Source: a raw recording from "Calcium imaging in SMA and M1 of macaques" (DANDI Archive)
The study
The authors express the calcium indicator GCaMP6f by AAV, mainly in projection neurons, in deep layers of the supplementary motor area (SMA) or primary motor cortex (M1) of rhesus macaques. They image the neurons through an implanted gradient-index lens with a head-mounted one-photon miniscope while the awake animal rests or reaches to touchscreen targets for reward.

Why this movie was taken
It is one of many recordings collected to compare activity at rest and during reaching. This one is SMA of female macaque Q, 5 years old, in a reaching session; reach times are not in the file. GCaMP6f brightens as calcium rises with firing. Left: raw fluorescence, mostly out-of-focus glow. Right: same field, local rise above each pixel's 25th percentile in this clip, diffuse glow removed, from 0 (black) to +1.5% (white); fine speckle is noise, and tissue movement can also outline vessels or steady spots. The clip is the last 600 raw frames (about 10 per s), averaged in threes: 200 frames, 0 to 59.64 s. The excerpt was placed around one randomly chosen event from the authors' table. No motion or bleaching correction is stated. Scale not recorded; the picture may be rotated or mirrored.

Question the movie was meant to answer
Which neurons in the field change in calcium during a reaching session, when, and are any active together or in a repeating order?

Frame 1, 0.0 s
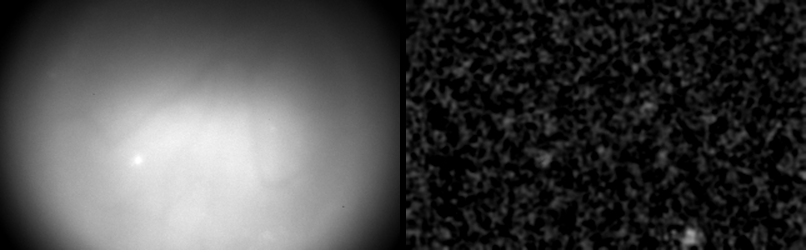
Deep-layer projection neurons of the supplementary motor area are mostly near their calcium baseline as the excerpt opens. SMA helps plan and sequence movements, and its deep pyramidal cells send output to motor cortex, striatum, brainstem and spinal cord. When such a cell fires, voltage-gated channels admit calcium, which binds GCaMP6f and brightens it. In other preparations, the signal rises within about a tenth of a second and decays over several tenths or longer as calcium is pumped out, so it summarises firing, especially bursts, rather than individual spikes.

In the raw view, glow from out-of-focus labelled cells and processes dominates, with faint dark bands that are probably blood vessels. One compact source, probably a strongly expressing soma, stands out; its brightness alone does not mean it is firing. It shows only a weak rise over baseline, which could be modest activity or slight tissue movement.

The clearest rise is a soma-sized patch near the field's edge, probably a neuron already in a calcium transient, whose onset we missed. Elsewhere, faint patches barely exceed noise. Without reach times, the test is whether these cells rise and decay independently, together, or in a repeating order.

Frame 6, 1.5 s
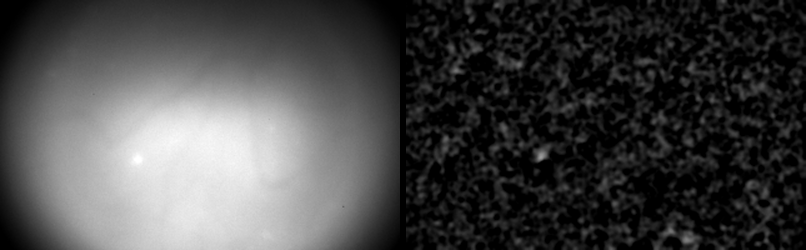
The edge neuron is probably coming down from its calcium transient: it holds its rise until about 0.9 s, then weakens and is faint and broken up by 1.5 s. A plateau followed by a fall fits continued firing that then slackens, letting pumps and exchangers clear calcium faster than it enters.

A second soma-sized patch, beyond the edge cell toward the side of the field, emerges around 0.6 s, persists at 0.9 s and is nearly gone by 1.2 s. It is probably a smaller, briefer transient in another neuron. Across the field, a compact spot also flashes at 0.9 s, rising about 0.7%, perhaps a few spikes in a third cell. These overlap the edge cell's signal but start later, and one overlap cannot establish an order.

The compact bright source also gains signal from 0.9 s, but I would not call this firing yet. Its rise lies to one side of the soma, with a dark patch opposite, and the tissue does shift slightly at this moment. The shift is well under a tenth of a soma's width, enough to rim a very bright cell but too little to explain the edge cell's dimming.

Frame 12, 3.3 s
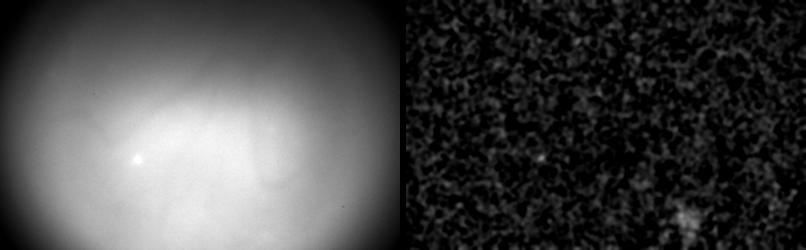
A second neuron near the field's edge begins a calcium transient at the end of this interval. The original edge cell stays weak from 1.5 to 3.0 s, with a small, lingering rise. By 3.3 s a broader, brighter patch stands beside it, centred about one soma-width farther into the field. Its quick appearance fits a burst of firing that lets calcium in faster than it is cleared. The new position showed no rise while the first cell was strongest at 0 to 0.9 s, so scattered light from that cell is a poor explanation, and a close, out-of-focus neighbour is more likely. I would not count this as a repeat or a sequence.

The compact source loses its lopsided rise, shrinking to a faint spot by 2.4 s. That fits tissue settling back after a small shift, though a decaying transient cannot be excluded.

Toward the opposite edge, a compact spot peaks around 2.7 s and is gone by 3.3 s. It stands clearly above the speckle and sits where a spot flashed at 0.9 s, so one neuron there is probably firing a few spikes at a time. Most of the field shows no clear coordinated activity.

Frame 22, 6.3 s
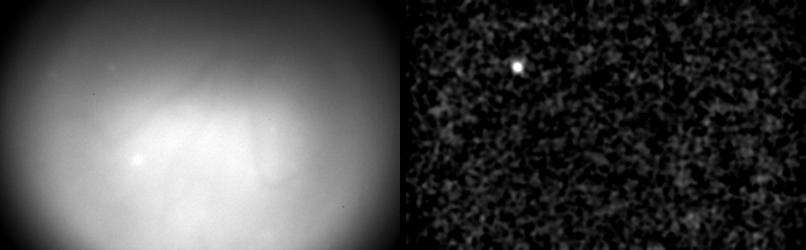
The neuron across the field from the edge cells, which had flashed weakly at 0.9 and 2.7 s, starts a strong calcium transient between 5.7 and 6.3 s. Its compact, round signal climbs to beyond the 1.5% display ceiling, and a faint spot also emerges there in the raw view. That abrupt rise, with no dark patch beside it, fits a burst of firing driving calcium entry rather than tissue shift. Further small rises at the same place at 4.8 and 5.7 s make it likely that this cell fires a few spikes repeatedly before its first large burst. Its sharper outline suggests a soma nearer focus than the broad edge patch.

The edge patch holds its rise through about 4.2 s, weakens by 4.8 s and nearly disappears by 5.7 s. This slow decline probably reflects firing that tapers off while calcium is cleared. The strong transients are therefore staggered, though one succession does not establish a sequence.

The first compact source flickers at 3.9 s and fades by 4.8 s, leaving firing and movement unresolved.

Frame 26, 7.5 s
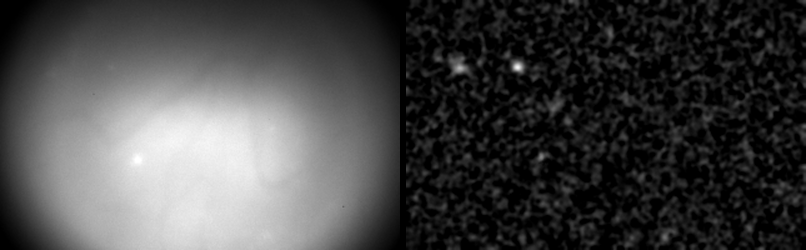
The strongly active neuron is coming off its burst while a neighbour begins a weaker transient. The first cell's signal is largest around 6.6 s, then shrinks and by 7.5 s has a dimmer centre, though still well above noise. Clipping at the display ceiling hides its true peak. This fast rise and slower fall fits a burst that has slackened, with pumps and exchangers now removing calcium and GCaMP6f releasing what it bound.

The neighbour, closer to the field's side, appears at 6.9 s and strengthens by 7.2 s, becoming patchier by 7.5 s. It brightens as the first cell dims, so it is unlikely to be light scattered from that cell, and tissue shift is also a poor fit. Its broad, soft outline suggests a soma out of focus. The two overlap with staggered onsets, which could reflect shared input or chance.

The compact source flickers weakly again at 7.5 s, too briefly to call firing.

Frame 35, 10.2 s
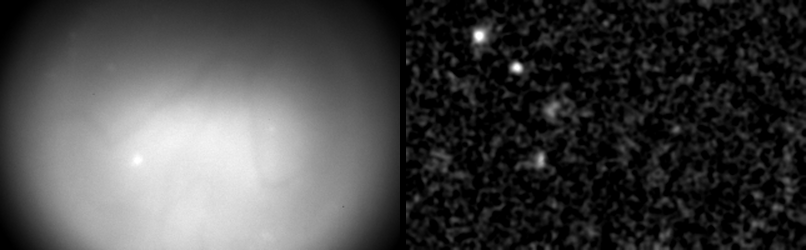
The strongly active neuron fires again before its first transient has fully cleared. Its signal falls to about a third of its peak by 8.7 s, recovers at 9.0 s, and reaches the display ceiling at 9.3 s, staying near it to 10.2 s. A second burst on residual calcium, followed by continued firing or slow clearance, would produce this. The compact, sustained rise in place points to real activity.

A nearby neuron joins it, emerging at 9.6 s and reaching the ceiling by 10.2 s. The two are now active together with staggered onsets, so shared input is possible but not shown. The earlier, softer neighbour meanwhile fades toward noise from 9.0 s.

Before this, a broad patch farther into the field flares at 8.1 s, at the same time as a soft patch near the field's side that lasts from about 7.8 to 8.4 s. The side patch is probably an out-of-focus neuron. The flare is strong for one frame and then weak for about two seconds. It lies beside a blood vessel, so a brief neuronal burst is likely but a vascular change is possible. The compact source holds a modest rise from 9.0 s, making activity more plausible, though its elongated shape leaves movement open.

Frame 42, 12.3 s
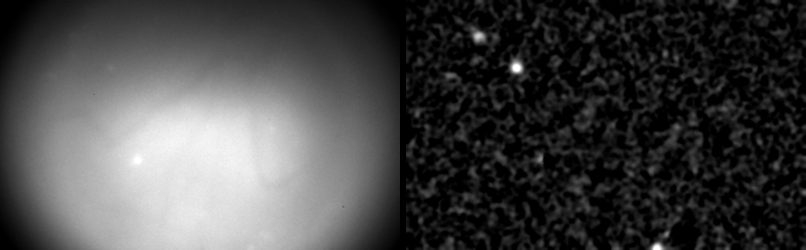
The two neurons active together at 10.2 s now part ways, which weakens the case for a single shared drive. The one farther into the field dims from 10.5 s to about a third of that level by 11.4 s, then rebounds strongly by 11.7 s and reaches the display ceiling by 12.3 s. A fall over about a second followed by a rise within 0.3 s fits calcium clearance, then a fresh burst. Its partner, nearer the field's corner, shows no matching rebound: it stays strong through 10.8 s and declines gradually, to about half its peak by 12.3 s. Tissue shift would not readily explain this compact, isolated recovery.

A new spot at the very edge of the field appears by 11.1 s and strengthens through 12.3 s. It could be a neuron firing, but a dark patch beside it and a small sideways tissue shift at this time mean that movement may be bringing a bright source into view. The compact source also gains a sharp dark flank, then shrinks, strengthening the movement explanation there. The diffuse patch farther in has faded by 10.8 s.

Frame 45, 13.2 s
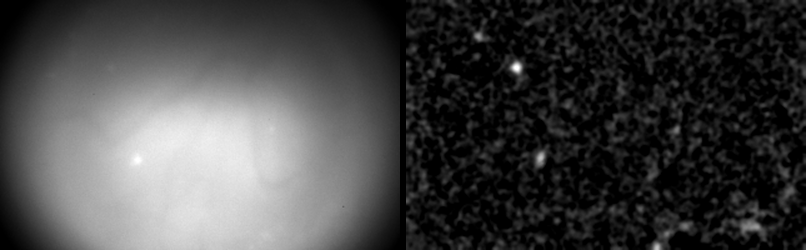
The strongly active neuron sustains its calcium rise, which fits continued firing or slow clearance after its latest burst. It stays at or near the display ceiling from 12.3 through 12.9 s and is only slightly smaller at 13.2 s. Its neighbour nearer the corner keeps fading to a small, weak spot, as expected if calcium removal now outpaces entry. Their divergence continues, so the overlap at 10.2 s still looks more like partial coincidence than a tightly shared drive.

Several broad, weak patches appear together at 13.2 s near the opposite corner. They could be out-of-focus neurons or processes becoming active together, but their irregular shapes and adjacent dark areas make tissue movement a serious alternative. The bright spot at the very edge weakens and stretches at the same time, which also suits movement.

The compact source regains a modest rise, but it is lopsided at 12.9 s and elongated at 13.2 s, so I still would not score it as firing.

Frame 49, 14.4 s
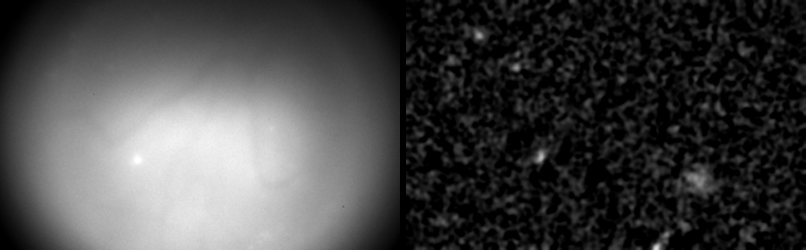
The strongly active neuron comes off its sustained transient. Its signal shrinks from 13.5 s and is weak by 14.1 to 14.4 s, as expected if firing has slackened and calcium removal now outpaces entry. Its neighbour nearer the corner stops fading: it holds a modest rise and by 14.4 s outshines the first cell, so their activity remains poorly matched.

Elsewhere near the field's edge, a compact spot flares at 13.5 s, falls by about half at 13.8 s and is faint by 14.4 s. Staying in place with a fast rise and slower decay, it is probably a neuron's brief burst. The irregular patches nearby behave differently, persisting at 13.5 s and largely vanishing by 13.8 s, which leaves movement open for them.

Farther into the field, a broad, soft patch emerges at 14.1 s and strengthens by 14.4 s. It could be an out-of-focus neuron starting to fire, but it lies across the edge of a curved blood vessel, so a vascular change is also possible. These staggered changes show no repeated order. The compact source's flickering, dark-flanked rise remains unresolved.

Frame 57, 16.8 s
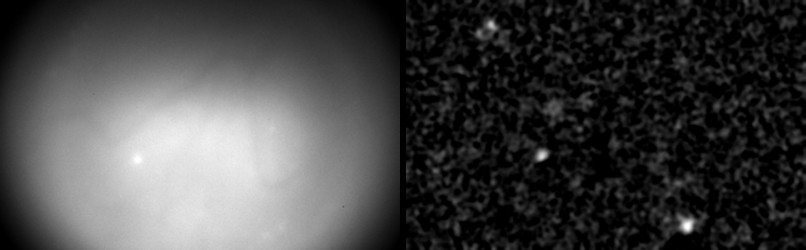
Two neurons probably become active together at 16.8 s, after about a second of little activity. A compact spot near the field's edge goes from noise at 16.5 s to beyond the display ceiling within 0.3 s, as expected when a burst drives rapid calcium entry. It sits where the spot flared at 13.5 s, so the same neuron is probably firing a second brief burst. At the same moment, a signal rises near the corner, more than a soma-width from the corner neuron, whose own long decay was still just visible at 15.6 s. That separation makes it a neighbour rather than a return of the same cell. Shared input could produce this synchrony. A dark patch lies beside the edge spot and the compact source becomes brighter and rounder, so a small tissue shift may contribute, but a repeat at one fixed point with a full, abrupt rise favours firing.

The broad patch on the vessel farther in does not build on its rise: it weakens by 14.7 s and is low by 15.3 s, with faint flickers after. The earlier strongly active neuron stays near baseline.

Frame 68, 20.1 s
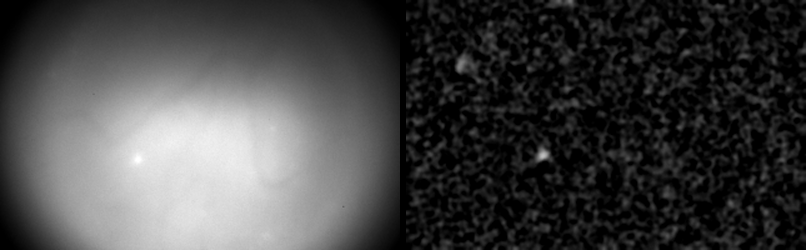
The two neurons that rose at 16.8 s now lose their calcium signals in place, which favours real firing over tissue shift. The edge neuron falls to about half its peak by 17.4 s, is faint at 18.0 s and reaches noise by 18.6 s, as expected when a short burst stops and pumps and exchangers clear the calcium. The corner cell's neighbour weakens over a similar period, with a small remnant to about 18.9 s. Their shared timing remains a single coincidence, so common input is possible but not shown.

After a quiet spell, a soft soma-sized signal appears at 20.1 s farther from the corner and closer to the field's side, absent at 19.5 s. It is probably a neuron starting a new transient, perhaps the softer neighbour seen around 7 s, which it largely overlaps.

The compact source never falls to baseline. Its sharp dark flank at 18.9 s, when a faint signal also appears at the opposite margin of the field, again points to movement, though sustained activity could contribute.

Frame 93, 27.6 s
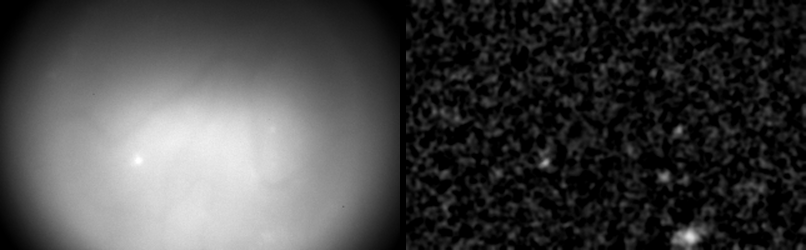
A neuron in the middle of the field is probably firing, and by 27.6 s another near the edge is in a strong calcium transient. The soft signal near the corner fades by 22.5 s and returns only weakly around 24 to 25.5 s; otherwise little is active until about 24 s.

By 24.9 s a compact mid-field signal, inside the loop of a curved vessel, is bright. It lies over a steady bright spot, but it rises and then dims in place through 27.6 s, while the tissue shift is far too small to produce a change above 1%, so a neuron that fires and then tapers off is the best reading. A weaker signal nearby becomes clearer as the first fades. That one lies against the vessel wall, where movement or a vascular change could produce it. The edge neuron is near noise at 27.0 s and approaches the display ceiling by 27.6 s. It occupies the same place as the edge patch that opened the movie, so it is probably that cell firing again.

The compact source's rise moves from one flank of the soma to the other as the soma itself shifts slightly, which strengthens movement as its explanation. No repeating order is evident.

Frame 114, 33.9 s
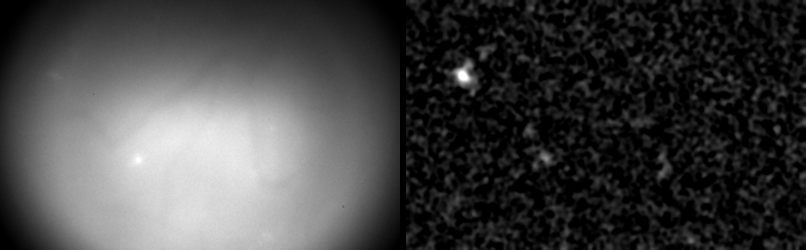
The edge neuron finishes a long calcium transient while a neuron across the field fires at least twice. The edge cell peaks near 28 s, takes about two seconds to fall by half, and is weak by 33.0 s. That decline is too slow for GCaMP6f decay alone, so firing probably tapers off.

The neuron across the field shows a moderate rise at 31.5 to 32.1 s and only a weak one at 33.0 s. By 33.9 s it reaches the display ceiling and rises about 2.4%, and its soma brightens in the raw view, which fits a stronger second burst. It is not the strongly active cell of 6 to 14 s, which lies several soma-widths away and has been silent since about 20 s, apart from a small rise at 32.7 s. It lies over a steady bright soma close to, and partly overlapping, the softer neighbour of 7 s, and may be that cell. A short extension beside it could be a dendrite or another neighbour.

The compact mid-field cell fades in place by about 29 s. At 28.8 s a separate streak follows the vessel, favouring a vascular or movement effect there. The compact source disappears, then returns weakly, still unresolved.

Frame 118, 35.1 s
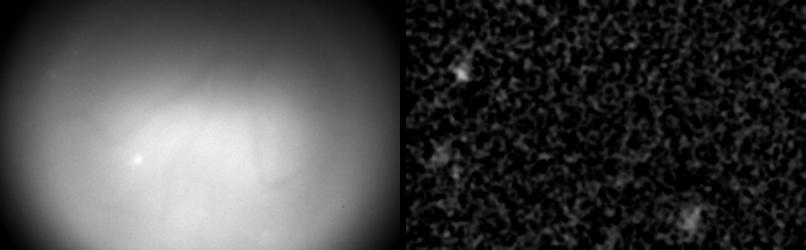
The bursting neuron across the field has probably slackened, and calcium is now being cleared. Its signal stays near the display ceiling through 34.5 s, shrinks at 34.8 s and is less than half its peak by 35.1 s. Halving takes about 0.8 s, slower than GCaMP6f reports after a few spikes, so some firing may continue into the decline. The extension beside it vanishes at 34.5 s and returns faintly at 34.8 s. That flicker leaves a dendrite, a weakly active neighbour and slight movement all possible.

As this cell declines, two broad, soft signals build. One, near the opposite edge, appears at 34.8 s and persists at 35.1 s. It lies where the broad patch stood at 3.3 to 4.5 s, not where the long edge transient has just ended, so it is probably that out-of-focus neighbour starting a modest transient. The other, toward the field's side, appears at 34.5 s where a soft patch stood near 8 s, and is probably another out-of-focus neuron firing again. They overlap without the same partners as before, which argues against a fixed group.

The compact source fades to near noise, still unresolved.

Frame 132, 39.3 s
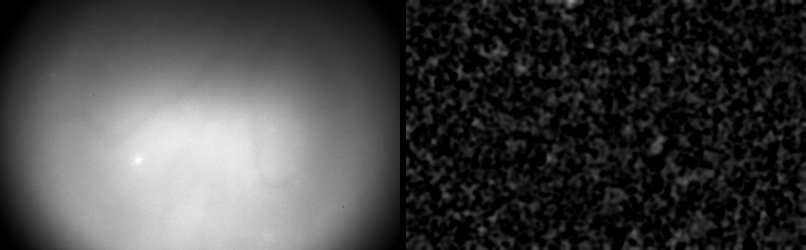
The neurons active at 35 s return toward baseline, while the strongly active cell of 6 to 14 s fires a new brief burst. The cell that burst at 33.9 s falls to a weak remnant by 35.7 s and lingers faintly to about 37 s. A rapid drop followed by a small tail fits the end of a burst, perhaps with a few later spikes. The broad signal near the opposite edge weakens from 35.7 s and is faint by 37.2 s, a modest transient that never built further.

Between these declines, the strongly active cell of 6 to 14 s returns, after near-silence since about 20 s and only a small rise at 32.7 s. Its compact signal appears at 36.0 s, peaks at 36.3 s with a rise of about 1.4%, and is near noise by 37.5 s, a brief burst in the same spot as before. It peaks as the other cell dims, so nothing here suggests tightly shared drive.

A signal also grows at the very edge of the field from 37.8 to 39.3 s, either a partly visible neuron or a source moving into view. The compact source flickers at 35.7 and 36.6 s, still unresolved.

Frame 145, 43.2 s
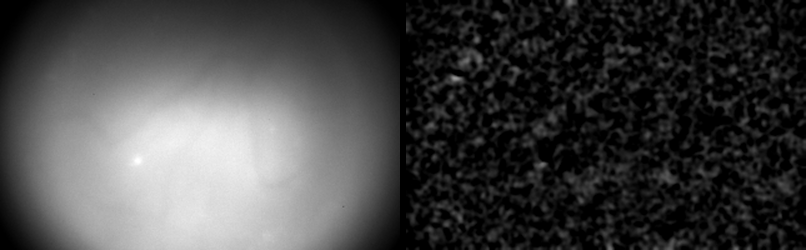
The strongly active neuron of 6 to 14 s fires another brief burst just after the last frame, and then this patch of SMA is mostly quiet. Its compact signal rises from near noise at 39.0 s to a clear peak of about 1.2% at 39.6 s and is weak by 40.5 s, as expected for a few spikes followed by calcium clearance. A smaller rise follows at 42.9 s. With those at 32.7 and 36.3 s, its last four peaks come 3.3 to 3.6 s apart, so this one cell may be firing in a loose rhythm.

Near the field's side, a small signal appears by 41.4 s, softens at 42.0 s and is brightest near 43.2 s. It forms a flattened crescent on one flank of the steadily bright soma that burst at 33.9 s, with a dark band beside it, and the tissue shifts in that direction over the same period. Movement is therefore the likely cause. The broader, ring-like patch next to it at 42.6 to 43.2 s is too close to noise to read.

The compact source also shows only a crescent on one flank at 40.5 s, while diagonal streaks appear nearby, again favouring movement. The signal at the very edge of the field persists without any clear new transient.

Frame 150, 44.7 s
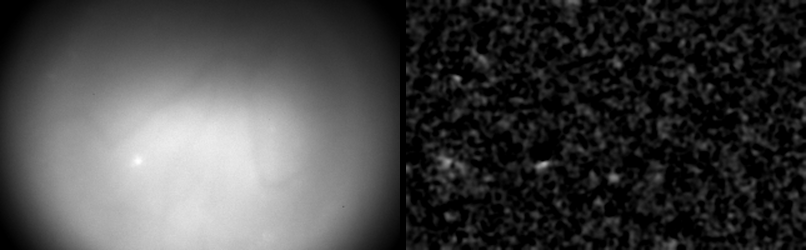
A neuron in the middle of the field fires a brief burst, giving one of the cleaner calcium transients here. Its soma-sized signal emerges from diffuse haze at 43.8 s, is compact and beyond the display ceiling at 44.1 s, then dims in place to half its peak by 44.7 s. That is not much slower than the roughly 0.3 s half-decay GCaMP6f shows after five spikes in hippocampal dendrites (PMC5138832), so firing probably stopped soon after the peak. The haze before it could be nearby processes or out-of-focus cells, but a small focus shift cannot be excluded.

Near the field's side, the flattened crescent beside the steady soma stays bright through 44.4 s and fades by 44.7 s, while the ring-like patch is lost in noise by 43.8 s. Farther along that side, a broad patch brightens from 44.4 s. It stands where soft patches appeared near 8 and 34.5 s, so it is probably the same out-of-focus neuron firing a third time.

The compact source rises too, but it elongates beside a dark flank, again suggesting movement, so its overlap with the mid-field burst is weak evidence for shared drive.

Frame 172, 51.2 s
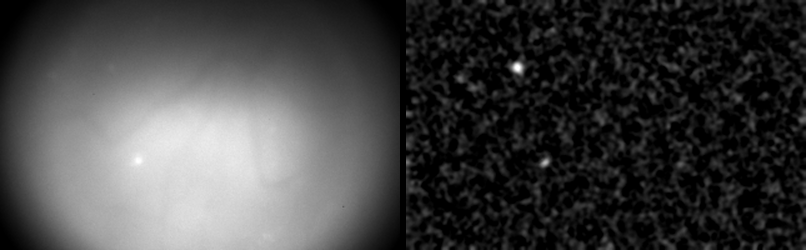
The strongly active neuron of 6 to 14 s fires in repeated bouts and is in its largest calcium transient of this interval around 51 s. Its round signal peaks at 46.8 s, is near noise from 47.7 to 48.9 s, rises strongly at 49.2 to 49.5 s, dips at 50.4 s, and reaches the display ceiling at 51.0 to 51.2 s, when a faint spot also shows in the raw view. Returning to the same point without a dark flank fits separate bursts, each partly cleared before the next. The last two come closer together than its earlier peaks, so any loose rhythm near 3.5 s is breaking into denser firing.

A weaker source closer to the field's side is visible at 46.8, 49.2 and 50.0 s and lost at 48.0 s, which hints at shared input. It lies on the flank of the steadily bright soma there, so movement could contribute, and it fades as the stronger cell peaks.

The broad side patch of 44.7 s rounds into a soma-sized signal at 45.9 s and fades by about 48.5 s, supporting a transient lasting some three seconds in an out-of-focus neuron. The mid-field burst does not resume here. The compact source keeps a weak, shape-changing rise, still unresolved.

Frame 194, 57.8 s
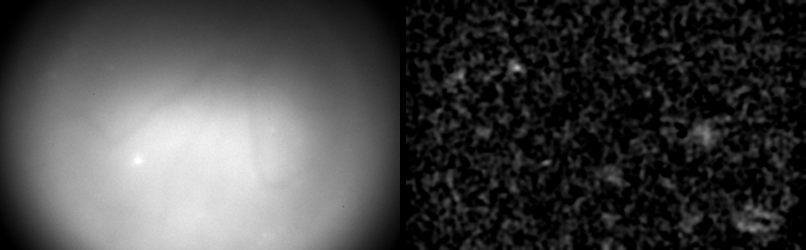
The strongly active neuron keeps firing in bouts, while the cell nearer the field's side that burst at 33.9 s fires again. The first cell's signal drops by 52.5 to 52.8 s, shows small peaks at 53.1 and 54.8 s, reaches the display ceiling at 55.7 to 56.3 s and weakens by 57.8 s. Repeated small rises before the large one fit renewed firing with calcium entry overtaking clearance. The side cell peaks near the ceiling at 53.4 s, then dims in place and is lost by 55.7 s. Their largest peaks are offset, which weakens the shared input I suggested at 51.2 s.

Mid-field, a soft signal at 54.5 s stands where the neuron burst at 44.1 s, so it is probably that cell firing weakly; a streak along a vessel's curve at the same moment leaves some doubt.

Near the edge, a broad patch rises at 55.7 s where patches stood at 3.3 and 35 s, just as the strongly active cell climbs to its ceiling, and it persists to 57.8 s. It is probably the same out-of-focus neuron. By 57.8 s a broad mid-field signal appears inside the vessel's curve, while a banded patch near the far side recalls that at 13.2 s and is similarly ambiguous. The compact source stays raised through 56.6 s, then thins to a sliver, so sustained activity remains unproven.

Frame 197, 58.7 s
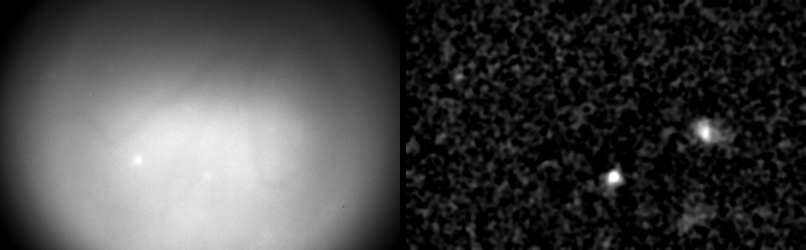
Two mid-field neurons fire strong bursts with staggered onsets, the clearest overlap of this late stretch. The one inside the curved vessel grows from a soft patch at 57.8 s to a bright soma-sized signal by 58.1 s and is near its peak by 58.4 to 58.7 s, though its outline changes slightly. The second, more compact cell is weak at 58.1 s, moderate at 58.4 s and clipped at the display ceiling by 58.7 s, when it also emerges in the raw view with a rise of about 3.4%. It occupies the same spot as the brief burst at 44.1 s, so this neuron is firing again, now with a different partner. Growth in place without a matching dark flank favours firing over tissue shift. A lag of about half a second could reflect shared input recruiting them in turn, or chance; the neuron inside the vessel's curve did not rise with the burst at 44.1 s, so no fixed pairing is evident.

The out-of-focus neuron nearer the edge, raised since 55.7 s, is clear again at 58.4 s before turning diffuse. The banded patch collapses to a streak at 58.1 s and then fades, favouring movement there. The strongly active distant neuron and the compact source fall near noise, so this activity is not field-wide.

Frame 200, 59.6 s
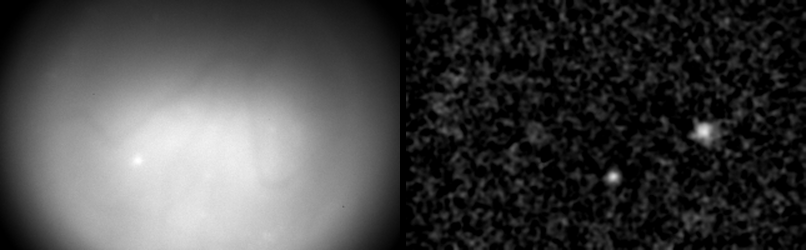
The two mid-field neurons now lose calcium at different rates, so they share an overlap but not a matching time course. The compact cell stays at or near the display ceiling through 59.0 s, shrinks by 59.3 s and is down to about half its peak at 59.6 s, while its spot in the raw view fades. That fits a burst that has ended, with clearance taking over. The neuron inside the vessel's curve stays soma-sized and keeps about four-fifths of its peak at 59.6 s, so it probably goes on firing longer.

Both signals stay in place while the bright compact source shows no clear rise, which argues against tissue movement. The weaker neuron nearer the edge fades toward noise.

The clip ends before either decay finishes. Across it, the strongly active distant neuron and several others fire more than once, but in small, shifting groups whose members change from one bout to the next. No repeating order is visible, and without reach times none of this can be tied to movement.

